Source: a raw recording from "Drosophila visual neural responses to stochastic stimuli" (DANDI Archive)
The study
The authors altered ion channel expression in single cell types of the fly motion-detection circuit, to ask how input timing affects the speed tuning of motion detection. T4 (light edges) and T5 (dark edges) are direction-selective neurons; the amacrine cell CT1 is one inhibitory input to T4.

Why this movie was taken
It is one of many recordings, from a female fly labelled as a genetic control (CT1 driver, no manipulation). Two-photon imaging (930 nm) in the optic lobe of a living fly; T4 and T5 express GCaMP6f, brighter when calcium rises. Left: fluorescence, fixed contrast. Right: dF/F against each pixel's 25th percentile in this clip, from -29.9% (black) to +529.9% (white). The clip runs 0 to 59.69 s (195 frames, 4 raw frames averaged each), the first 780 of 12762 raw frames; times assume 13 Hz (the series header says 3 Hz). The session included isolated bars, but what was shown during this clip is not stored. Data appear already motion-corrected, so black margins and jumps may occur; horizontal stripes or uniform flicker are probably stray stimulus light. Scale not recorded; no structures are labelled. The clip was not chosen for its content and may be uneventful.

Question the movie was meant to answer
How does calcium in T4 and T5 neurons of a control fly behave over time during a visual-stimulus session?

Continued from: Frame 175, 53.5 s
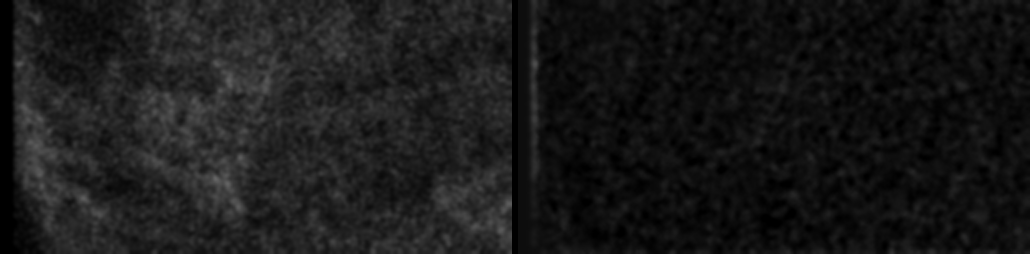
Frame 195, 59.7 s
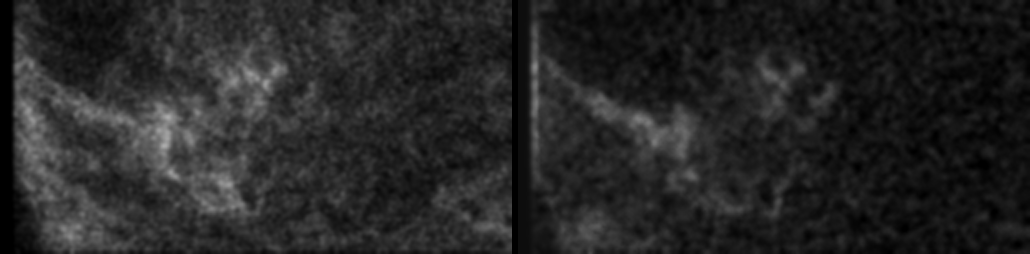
The T4/T5 processes stay at rest until about 57.5 s, then one group raises its calcium together. The oblique neurite and upper spots brighten faintly at 57.8 s, and by 58.8 s GCaMP6f signal fills the neurite, its branched inner end and the upper spots, with a thin curved strand below and haze in the lower corner. The group is still active at 59.7 s, almost two seconds after onset, and the upper spots and corner are brightest then. Nothing travels, and the outer side stays near baseline.

Sustained or repeated synaptic drive would hold calcium up this way. The same neurite and spots were active together near 0.3 and 9.5 s, so they probably share an input. The mesh hardly shifts, which favours calcium over displacement.

Across the clip, waves ran outward near 12 and 24 s and inward near 33 and 46 s at similar speed, with in-place episodes near 0.3, 9.5 and now 58 s. Recordings from four other control flies show fronts within about a second or two of those four times, also reversing between the second and third, so a stimulus on a shared schedule probably drives them. The clip ends before recovery, and direction selectivity remains untested.

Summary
T4 and T5 compute motion from local inputs that arrive with different delays. In other work, each subtype prefers one of four directions and sends its axons to one lobula plate layer [PMC5997761]. Here these neurons were mostly quiet, with two kinds of calcium episode. In four waves, activity passed through neighbouring processes: outward at 12.0–13.2 s and weakly at 24.0–25.2 s, inward at 32.6–34.5 s and weakly at 45.2–46.8 s. All four crossed roughly 0.35–0.39 of the imaged width per second. In other episodes groups brightened in place: a broad rise at 0.3 s that faded over three seconds, an oblique neurite and upper processes from about 9 s and again from 57.8 s, and a lower corner alone near 28.9 s. The corner was also strongly active during both strong waves and recovered slowly, with time constants of about 1.1–1.6 s. Fading in place fits calcium clearance after drive ends. The tissue mesh usually moved by little more than one percent of the image width, too little to carry the waves, though depth shifts may have shaped some details.

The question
The movie answers this partly. Calcium in the control T4/T5 processes stays low for seconds, then rises in local groups and returns to baseline; dF/F is flat at 31.1 s, while a band beyond the inner mesh and the corner are strongly active at 12.0 s. Successive recruitment is clear at 12.0–13.2, 24.0–25.2, 32.6–34.5 and 45.2–46.8 s, and recovery from 35.1 to 38 s. Stimulus timing is not stored, but four other control flies show fronts at nearly the same four times, reversing between the second and third, so these waves are probably responses to stimuli on a shared schedule rather than spontaneous activity or movement. Direction selectivity and speed tuning still cannot be judged, because the stimuli are unknown and T4 and T5 share one label. The conflicting frame rate makes durations and speeds provisional.

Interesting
First, two outward waves were followed by two inward ones at similar speed, as bars or edges moving at one speed in opposite directions would produce. I am confident in the waves and fairly confident that they are stimulus-driven. The stored stimulus log, or bars moved in known directions, would test it.

Second, the first wave in each direction reached several-fold higher dF/F than the second and came with strong corner activity; the weak ones had neither. Light against dark bars, different T4 and T5 contributions or adaptation could explain this. Confidence in the difference is high, in any cause low. Bars of known contrast with T4 and T5 labelled separately would separate these.

Third, the oblique neurite and upper spots were active together near 0.3, 9.5 and 58 s without travelling, which suggests a shared, more sustained input. Confidence is moderate. Correlations across the full recording, plus sparse labelling and a calcium-insensitive marker for movement, would test it.

Fourth, the corner formed a ring around a dark centre and recovered slowly. It could be processes around an unlabelled structure or a cell body with slower calcium clearance. A z-stack with nuclear and membrane markers would tell.

